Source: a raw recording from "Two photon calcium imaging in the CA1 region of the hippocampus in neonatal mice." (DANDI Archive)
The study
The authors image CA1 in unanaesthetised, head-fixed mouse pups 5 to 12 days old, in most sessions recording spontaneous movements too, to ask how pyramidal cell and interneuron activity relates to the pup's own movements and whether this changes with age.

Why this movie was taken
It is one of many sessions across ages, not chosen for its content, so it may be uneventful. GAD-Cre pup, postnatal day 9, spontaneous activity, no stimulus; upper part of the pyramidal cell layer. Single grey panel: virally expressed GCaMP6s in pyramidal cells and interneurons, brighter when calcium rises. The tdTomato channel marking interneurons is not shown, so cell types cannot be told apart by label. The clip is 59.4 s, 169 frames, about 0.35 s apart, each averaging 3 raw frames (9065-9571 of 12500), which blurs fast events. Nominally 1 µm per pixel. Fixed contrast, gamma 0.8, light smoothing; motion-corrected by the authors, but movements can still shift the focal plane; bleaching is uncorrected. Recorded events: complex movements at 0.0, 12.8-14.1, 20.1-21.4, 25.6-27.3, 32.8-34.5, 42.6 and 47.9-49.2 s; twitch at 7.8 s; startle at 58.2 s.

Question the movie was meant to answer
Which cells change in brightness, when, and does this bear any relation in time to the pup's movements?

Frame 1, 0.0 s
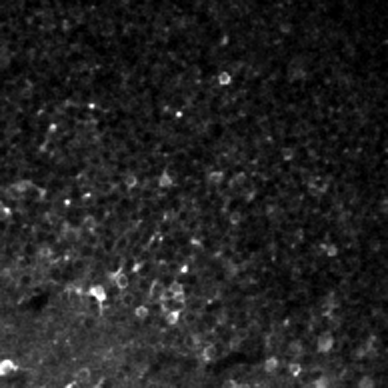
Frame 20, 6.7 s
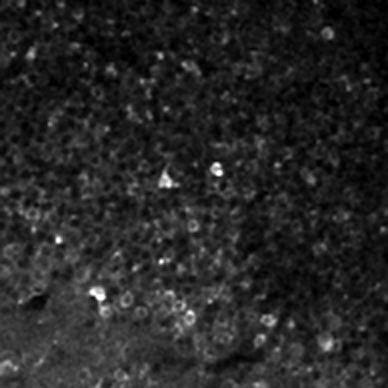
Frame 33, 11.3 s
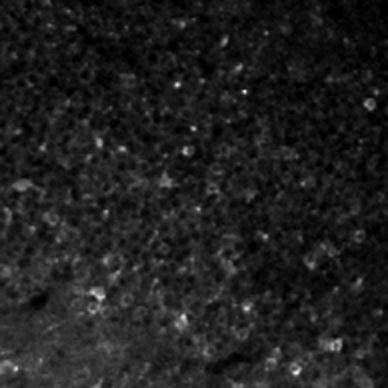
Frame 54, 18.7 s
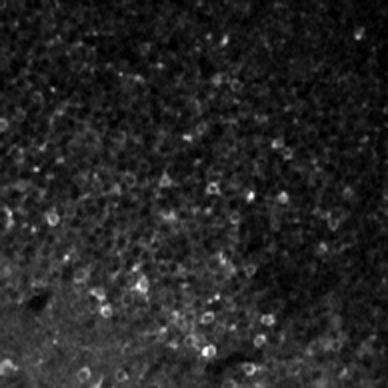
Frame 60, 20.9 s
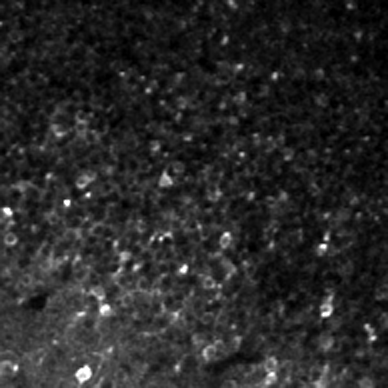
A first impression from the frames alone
A fixed, sparse set of compact structures is recruited at every complex movement and at the startle. Seen: the same spots are bright at 0.0 s and again after 12.8, 20.1, 25.6, 32.8, 42.6, 47.9 and 58.2 s. They rise within about half a second, peak at roughly 0.6-1.2 s and fade smoothly. At 42.6 s they brighten while the tissue texture is steady, which argues against focal shift. Known: GCaMP6s fades over a second or more, so the smooth loss fits calcium clearance. Inference: this is consistent movement-linked input to particular neurites, perhaps interneuron dendrites, beaded axons, or dendrites of a pyramidal subset. The background expects movement to modulate CA1, but such a reproducible, mostly non-somatic set within an otherwise changing population is not explained by it.

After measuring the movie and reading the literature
Compact spots brighten with most pup movements
In one minute of recording from the hippocampus of one nine-day-old mouse pup, a sparse set of compact bright structures lit up within about a second of most larger body movements: structures picked using six movements lit up again at the seventh in 107 of 157 tests (68%).

What cannot be settled comes first. Cell type, parent cells and stability over the session are untested: the interneuron label is not shown, there is one plane, and this is about 59 s of a session of roughly 24 minutes.

What is seen is a sparse set of compact structures in CA1 of one nine-day-old pup that brighten after most larger movements. Chosen from six onsets, they rose at the seventh in 107 of 157 tests; the same procedure at 43 shifted sets of times gave 13 of 54. Eighty-five points rose at five or more of seven onsets, against at most 12 by chance. The response begins 0.2-0.5 s after onset, peaks near 0.9 s and decays over 0.9-1.7 s, as GCaMP6s would.

The set is neither complete nor exclusive. About a third of held-out tests failed, only 6 of 19 top structures rose at all seven onsets, and up to 42% are active around the twitch and 32% near 37 s, when no event was recorded. Several members look like cell bodies, including one of the reader's 'pair'.

Could the recording have made this? Averaging three raw frames blurs onset order but cannot create transients lasting 1-2 s; there is no projection, and the excerpt was not chosen for content. Movement can shift the plane. Regressing out nine-block displacement halves the step, from 1.54 to 0.72 SD, but it still exceeds all 164 shifted sets, and the spots keep rising after displacement subsides. Displacement may contribute; it is unlikely to be the cause. Field brightness explains little of the step.

The likeliest source is interneuron bodies and processes, about 65%. The source paper reports interneurons and, at P9-10, GABAergic axons rising after movement, while pyramidal cells become suppressed, with P9 as the turning point. Here only 7 of 563 ring-shaped cells away from the spots are movement-locked, and ring brightness 2.5-4 s after movement averages 19% below its earlier level (p=0.012 against shifts). But locked rings recur as well as spots do (20 of 30), no like-for-like comparison succeeded, and the network often swells before the movement, so neither cell type nor inhibition is shown.

Replication is weak. A different field in the same pup recurs in 39 of 121 held-out tests against 14 of 96 by chance, and an unused twitch recruited 10 of 20 spots. Two other P9 pups gave nothing above chance, with little power.

Left as new beyond the source paper is only the recurrence of individual structures from movement to movement. Overlaying tdTomato and using all 12,500 frames would decide the rest.

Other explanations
1. Dendrites of a movement-responsive pyramidal subset, or pyramidal somata clipped by the plane: ~22%. For: spots lie among cell rings, size fits, synapsin GCaMP labels all neurons, and 20 of 30 held-out tests succeed for locked rings. Against: few rings are locked. Not excluded.
2. Displacement or focus shift as the main cause: ~5%. For: block shifts reach 0.38 px in movement frames, rho 0.40 with spot brightness; nine-block regression halves the step, so some contribution is possible, although 18 regressors also remove real signal. Against: a step remains above all 164 shifts; brightness outlasts displacement by 1-2 s; at 42.6 s displacement falls to 0.10-0.12 px while spots rise and texture correlation stays 0.84-0.85. Axial motion cannot be measured directly.
3. General network swell: ~5%. For: correlation with field brightness 0.51, and up to 42% of spots join around 7.8 s. Against: the step survives removal of field brightness (1.47 against 0.82); the 18-19.5 s swell recruits at most about a quarter.
4. Extrinsic axons: ~3%. 4-7 µm is large for axons.

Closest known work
Nearest opened: PMC9363116 (passages). Same: data, region, method; interneurons and, at P9-10, GABAergic axons rise after movement; pyramidal cells suppressed after P9. Differs: population histograms and axon-targeted GCaMP. Left as new: only the event-by-event recurrence of individual compact structures in one field.
PMC6428725 (opened, passages): adult CA1 oriens/alveus interneuron dendrites show spreading calcium events in locomotion. Same: movement-linked interneuron dendritic calcium. Differs: adult, identified cells, running.
PMC10217913 (abstract only): somatosensory stimulation evokes early sharp waves in neonatal rat hippocampus; a possible input route.
PMC10808551 (abstract only): adult PV interneurons rise with running speed.

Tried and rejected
'Every spot at every movement': rejected, 6 of 19 do so even in the selected set. 'Only at movements': rejected. 'Mostly non-somatic': partly kept. Displacement as sole cause: rejected on time course and regression, with a partial contribution left open. Automatic ring/compact sorting failed (no rings found although plainly visible); its comparison is discarded, including its 23 of 254 compact foci locked, so I do not claim that compact structures lock more often than rings in a like-for-like test. Movement type: one twitch in the main clip gives a weak response in 42%, one in the other movie recruits 10 of 20; selectivity for complex movement is not shown.

